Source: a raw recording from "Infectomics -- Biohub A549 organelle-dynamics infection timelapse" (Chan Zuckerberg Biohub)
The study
Live A549 human lung adenocarcinoma cells carrying fluorescent reporters were filmed over time on the Mantis label-free and light-sheet microscope, either uninfected or after Zika or dengue virus infection (MOI 5 for each virus with this marker).

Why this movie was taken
It is one of 81 fields from the Zika well, collected systematically, not chosen for an event; it may be uneventful. Fields of one well can overlap, so they are not independent replicates. Left panel: fluorescence, green = CAAX-mScarlet (plasma membrane), magenta = H2B-IFP (nucleus). Right panel: label-free phase of the same field, one plane. No channel reports which cells are infected. 11 frames, 120 min apart, 5 h to 25 h after infection (taking the archive's 'hours post perturbation' as the first frame); 0.260 µm per pixel. Fluorescence is a projection that may not span the cells' whole depth, reduced in size, at gamma 0.7 with fixed contrast; the brightest parts can saturate. No correction for bleaching, drift or focus was added.

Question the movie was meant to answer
Do cell shape, plasma membrane, nuclei, division or cell number change between 5 and 25 h after Zika virus was added, and how does this compare with uninfected fields?

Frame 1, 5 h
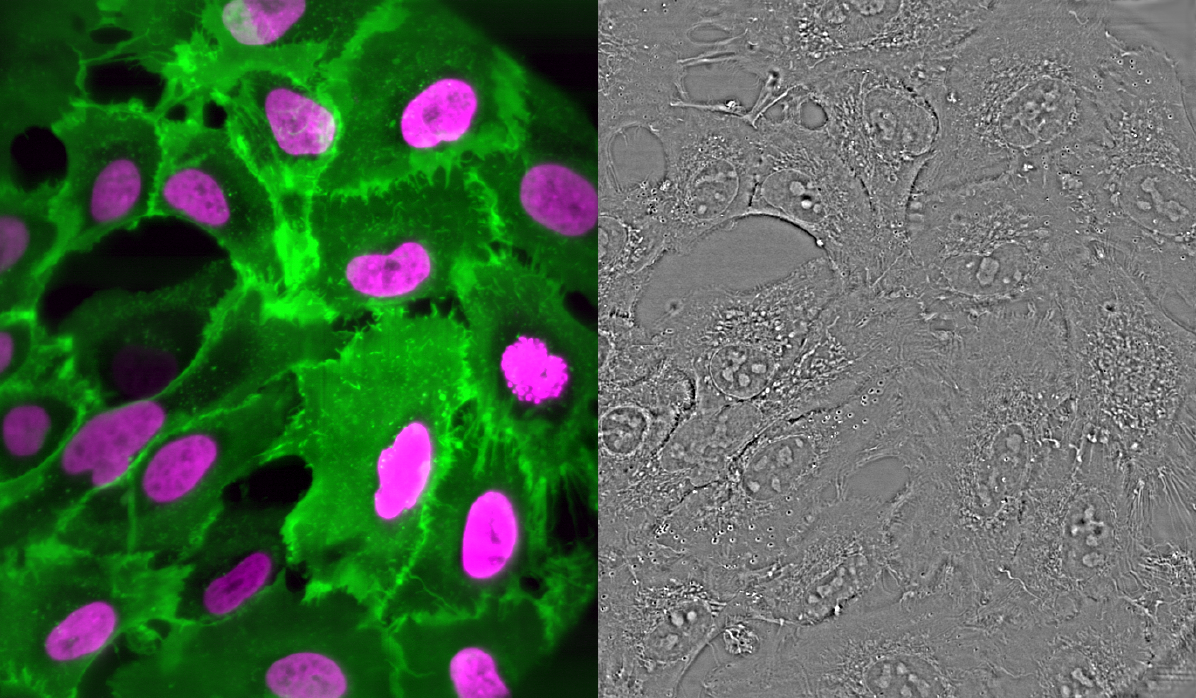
These A549 cells, a lung epithelial tumour line, form a flat, dividing sheet with incomplete contacts. CAAX-mScarlet carries a lipid anchor that holds it mainly to the inner face of the plasma membrane, so it reports cell edges and protrusions. H2B-IFP sits in nucleosomes and reports chromatin and its condensation. Zika virus is known to enter by endocytosis and replicate on remodelled ER in the cytoplasm. In other studies it can later cause swelling, vacuoles and death, so the film asks whether shape, membrane, nuclei or division shift by 25 h. Neither marker shows which cells carry virus.

At 5 h the sheet looks healthy. Cells are well spread around several cell-free gaps, and their borders bear fine spikes and ruffles where neighbours meet or overlap, consistent with active adhesion and migration. Most nuclei are smooth ovals whose nucleoli exclude H2B and stand out in phase. Reporter level varies greatly between cells, probably through uneven expression. One cell at the right has condensed its chromatin into knobbly clumps, with no distinct nuclear outline or nucleoli in phase. It is most likely in late prophase or prometaphase; early apoptosis is less likely in so spread a cell, and the next frame may decide. I see no clear cytopathic effect yet.

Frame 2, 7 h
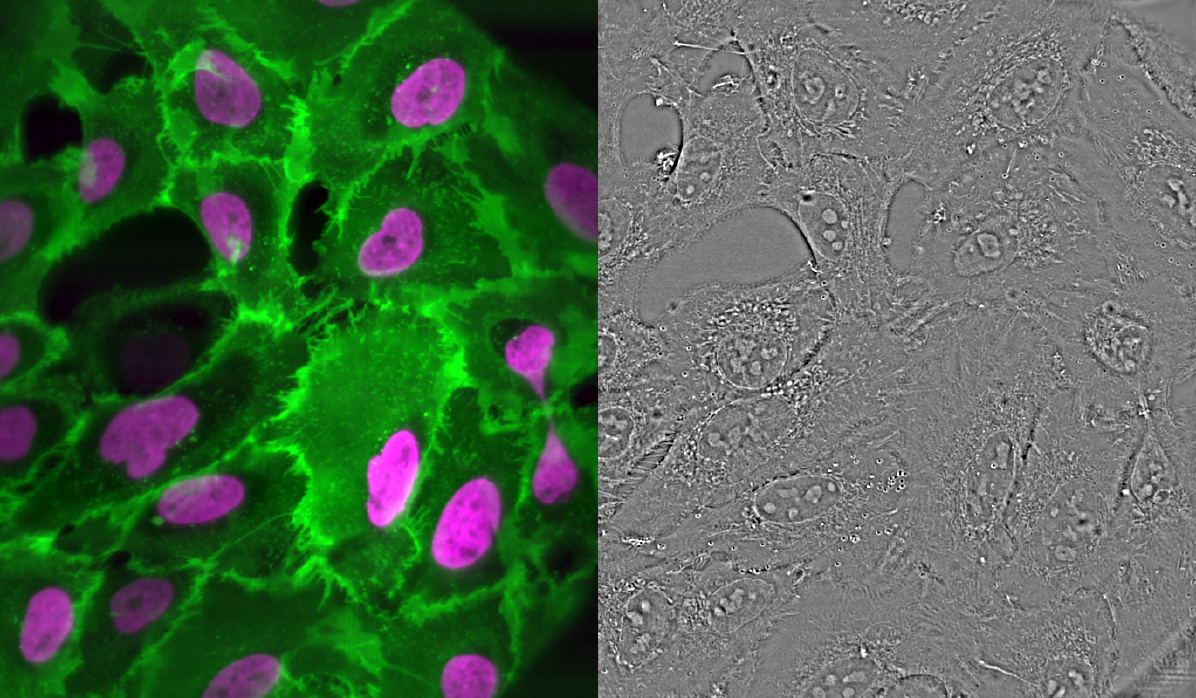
The cell with clumped chromatin at 5 h was in mitosis, not apoptosis: its chromosomes have since separated into two daughter nuclei, and both have decondensed enough for phase to show internal structure again. Segregation looks incomplete, however. Both nuclei taper toward each other, and a thin H2B-positive thread runs between them where the cells narrow. This is most likely a chromatin bridge, DNA still tangled or fused between sister sets, pulling on both nuclei as the daughters spread apart. In other cells, such bridges can delay the final cut between daughters, or break. They occur in uninfected tumour lines too, so one case cannot be blamed on Zika.

Elsewhere the sheet keeps remodelling. Spreading cells have closed the gap left of the brightest spread cell, while another has opened between two cells above it. Nearby, one large nucleus has become more deeply lobed. Cells remain flat and spiky-edged, with no clear virus-induced swelling or death.

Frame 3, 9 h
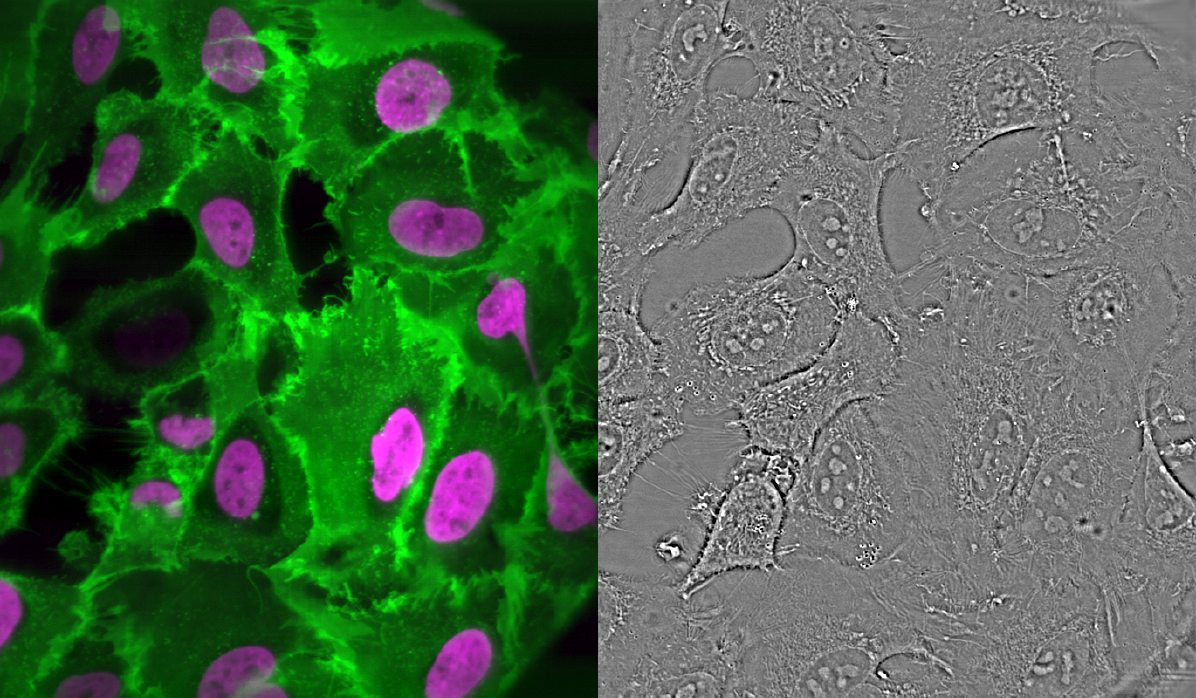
The bridged daughters are pulling apart without being able to separate. Their nuclei have moved farther from each other, and the H2B-positive thread between them is longer and thinner but unbroken, which supports a chromatin bridge stretched as the daughters migrate. The upper nucleus is drawn out toward the thread and carries a small, faint H2B bud on its far side, possibly a bleb or micronucleus.

A second cell has probably divided. Where the large lobed nucleus lay, two small nuclei now sit apart with their flatter sides facing away from each other, in compact cell bodies. Mitosis fell between frames, so breakup of the lobed nucleus cannot be fully excluded. Thin CAAX-positive retraction fibres cross the newly exposed space beside them, as expected when a cell rounds up and leaves its adhesions behind.

Above the brightest cell, the gap between two neighbours has widened. Active division and motility argue against a general cytopathic effect at 9 h, though infection status remains unknown.

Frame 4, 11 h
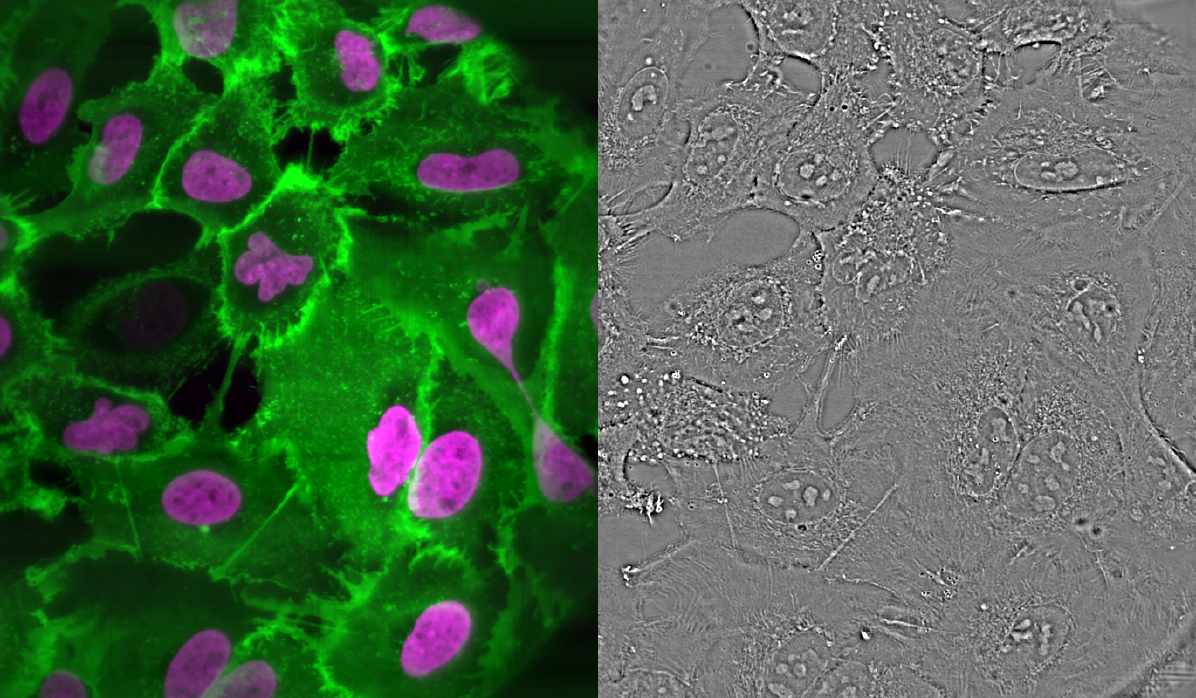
The second division is now better supported: the two small nuclei have most likely become two lobed nuclei in separate, membrane-bounded cells, which makes breakup of one nucleus less likely. One daughter has probably crawled into the gap above the brightest cell and now largely fills it, leaving a thin CAAX-positive strand behind, either a retraction tail or a remnant of the link to its sister. The other stays compact and rich in granules in phase. Both nuclei expanded into deep lobes, resembling the mother's shape. Uneven envelope reassembly around scattered chromosomes, or an inherited lamina or ploidy defect, could explain this; neither is specific to Zika.

The older chromatin bridge still has not broken, but its nuclei have moved closer and the thread is shorter, so the tension on it has probably eased. The small H2B bud persists, now rounder, consistent with a micronucleus or bleb. Neighbours keep migrating and reshaping, without obvious general cytopathic change.

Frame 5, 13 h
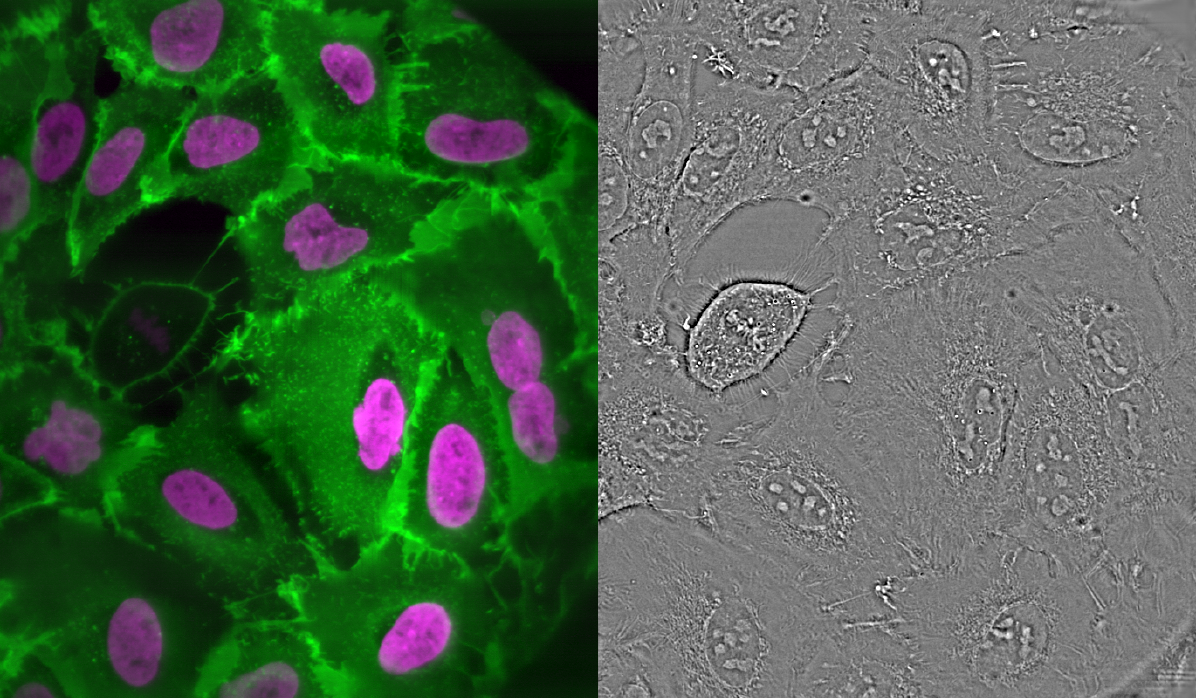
The bridged daughters have most likely failed to separate and are becoming one binucleate cell. Their nuclei have swung together until they touch end to end, the H2B thread is no longer visible, and I see no CAAX-positive border between them. Both have regained oval outlines, as expected once the pull on them is released. Chromatin caught in the division plane can make the cleavage furrow regress in other cells. A remaining short bridge, or two separate cells overlapping, cannot be excluded. The small bud persists on the upper nucleus, and a similar faint one now shows on the lower.

The weakly labelled cell at the left has probably entered mitosis. It has pulled in and thickened, leaving retraction fibres; its nuclear outline is gone in phase, and its faint H2B is gathered into a small oblique patch, possibly a metaphase plate. Early death is the alternative.

Both lobed-nucleus daughters have flattened, and the upper one has spread over its neighbours as its lobes became shallower. Continued division and spreading still show no general cytopathic effect.

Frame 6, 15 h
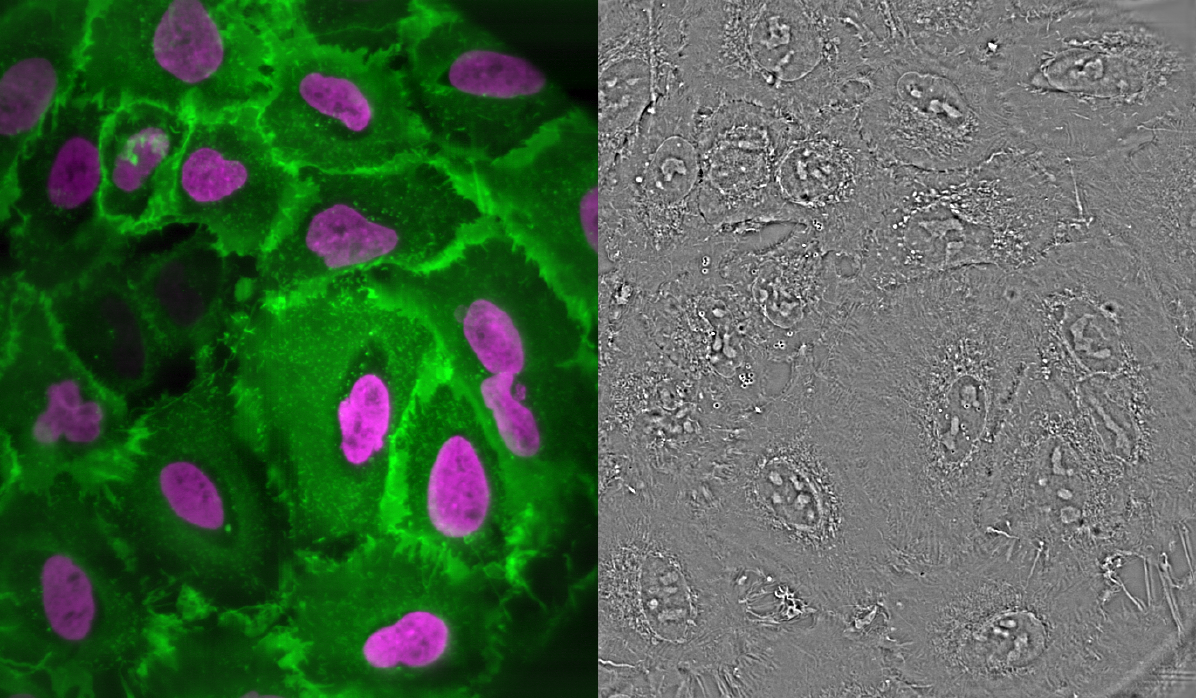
The weakly labelled cell has completed mitosis: two faint H2B nuclei now lie apart where its chromatin plate was, and phase shows the upper daughter with a nuclear outline and internal structure again. This confirms metaphase at 13 h and rules out early death. The daughters have flattened and, with spreading neighbours, nearly closed the gap beside them.

The older pair is not resolved, correcting my view that the pull had been released. A short H2B-positive neck still joins its nuclei; the lower one is now narrow and bent there, with a chromatin bud beside it. The connection probably still transmits force as the cell moves, while the upper nucleus keeps its bud.

At the upper left, one cell has contracted, with a bright CAAX rim and CAAX-positive patches overlapping its nucleus. These may be folded surface membrane, clustered endomembranes or an engulfed fragment. Pre-mitotic rounding, stress or infection are all possible. The rest of the sheet remains flat, without general cytopathic effect.

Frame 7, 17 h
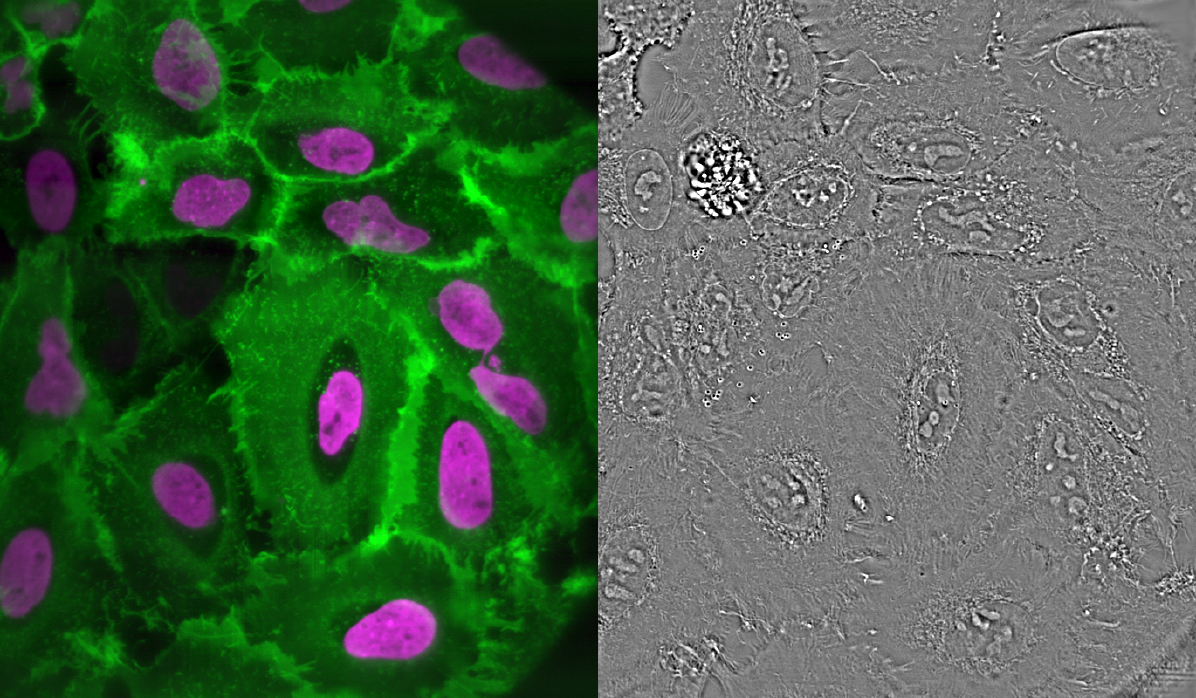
The contracted cell at the upper left has most likely died. Where it lay, phase now shows a round, coarsely knobbled body, and its intact H2B nucleus is gone, leaving only a small H2B speck beside a dense CAAX-positive mass. This fits apoptotic blebbing and chromatin breakdown, so contraction at 15 h was probably early stress or dying rather than pre-mitotic rounding. A mitotic cell should show condensed H2B, although a rounded cell may rise above the projected depth. Zika can kill cells, but tumour cells also die spontaneously, and infection status is unknown.

The coarsely granular mass at the upper-left corner is different. It holds two small, intact H2B nuclei, at least one irregular, separated by CAAX-positive borders, where one larger oval nucleus lay at 15 h. The cell has most likely just divided into two compact daughters, although the frame edge cuts it off.

The chromatin bridge has drawn out again: the two nuclei have moved apart, each tapering into a thin H2B thread, and the chromatin bud beside it now looks like a separate micronucleus. Fusion into one binucleate cell is therefore unproven. The upper lobed daughter's nucleus has deepened its lobes again, while the lower one's has stretched and pinched. Most other cells remain flat and attached, so death is local.

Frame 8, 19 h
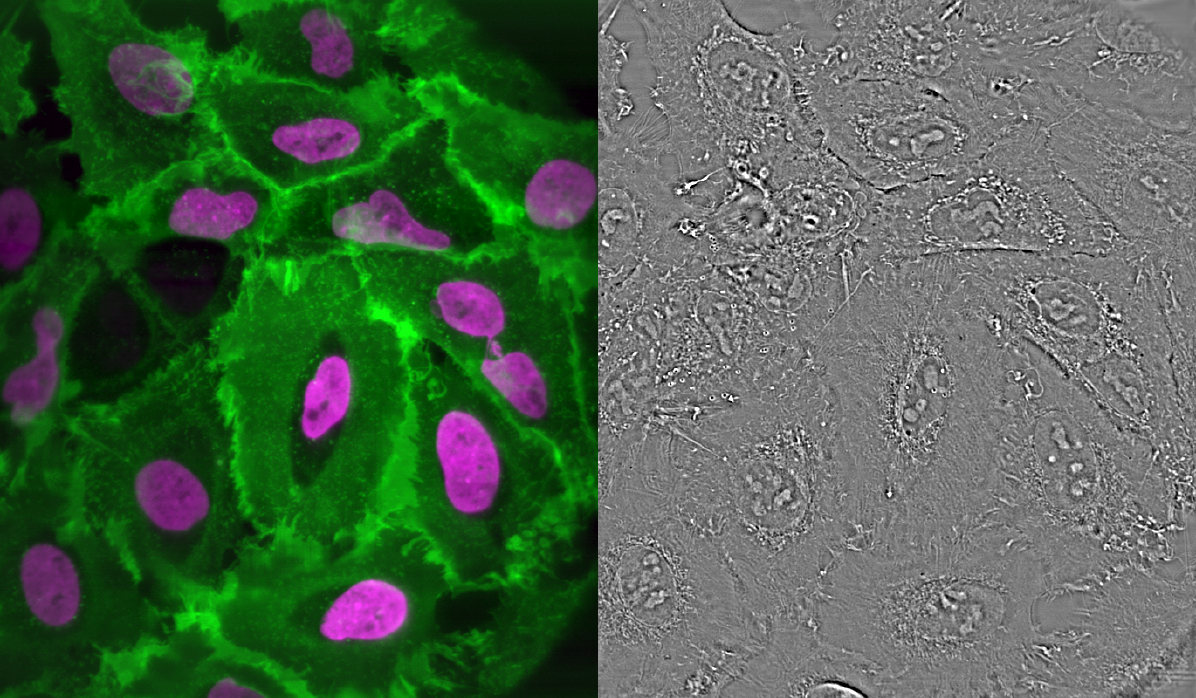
The sheet is sealing over the site of cell death. The knobbly body is gone, leaving bright, scattered fragments in phase beside and over the neighbour that lay against it, while CAAX-positive cells cover much of the area. No daughter nuclei have appeared there. The corpse probably broke up or detached, though neighbours may have engulfed pieces; its loss supports death at 17 h but not its cause. At the upper right, one H2B nucleus is no longer visible, but phase still outlines a nucleus just beyond the lit area, so that cell most likely moved out of the light rather than died.

The chromatin bridge persists with the micronucleus still beside it and the upper nucleus keeping its bud. The thread is no shorter than at 17 h, with the nuclei still about 23 µm apart centre to centre, so the sisters remain tethered some 12 h after division. Next to them, a neighbour has probably withdrawn part of its edge, opening a narrow gap and showing curled CAAX-positive loops, perhaps folded membrane or large endocytic vesicles rather than virus-specific vacuoles. At the left, the lower lobed daughter has drawn its pinched nucleus into a longer dumbbell, about 32 µm by 11 µm, as it spreads along its neighbours. Most cells remain flat and attached, without widespread cytopathic change.

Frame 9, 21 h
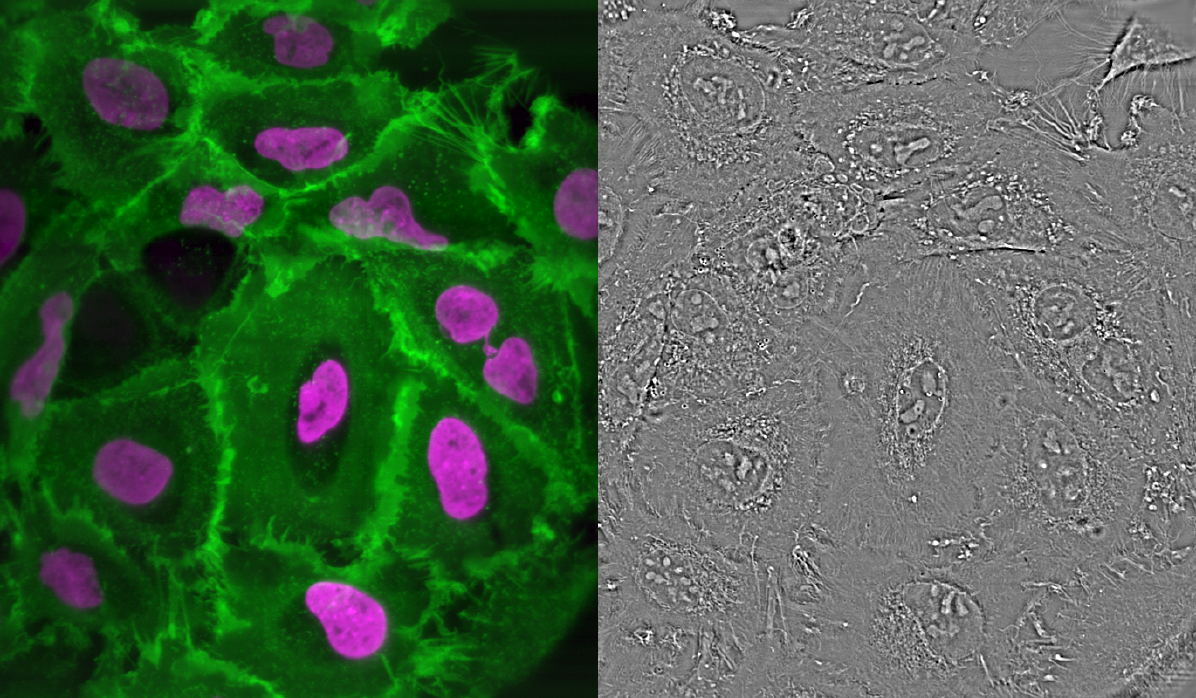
Cells at the upper right have lost contact and pulled back, opening a gap in the sheet. One edge there trails a fan of long CAAX-positive fibres, most likely retraction fibres still held at old adhesion sites, and phase shows a thick, triangular cell drawn up beside the new space. Migration could do this, as could contraction before death or division; the triangular cell's nucleus cannot be judged because fluorescence barely reaches that corner.

Elsewhere neighbours are closing space: the narrow gap beside the bridged pair has sealed and its curled loops are gone, so that withdrawal was transient. Around the death site, phase now shows thin-rimmed bodies along the neighbour's nucleus and a coarse inclusion against the nucleus of the weakly labelled upper daughter. Engulfed corpse pieces would fit this place and time, but no marker confirms it. The brightest cell holds a CAAX-lined ring matching a round body in phase, probably a macropinosome or other large endocytic vacuole. A single one is not evidence of Zika vacuolation.

The H2B bridge and its micronucleus persist about 14 h after division. The upper nucleus has rounded while the lower still tapers toward the thread, suggesting uneven or reduced pull. Most cells remain flat and attached.

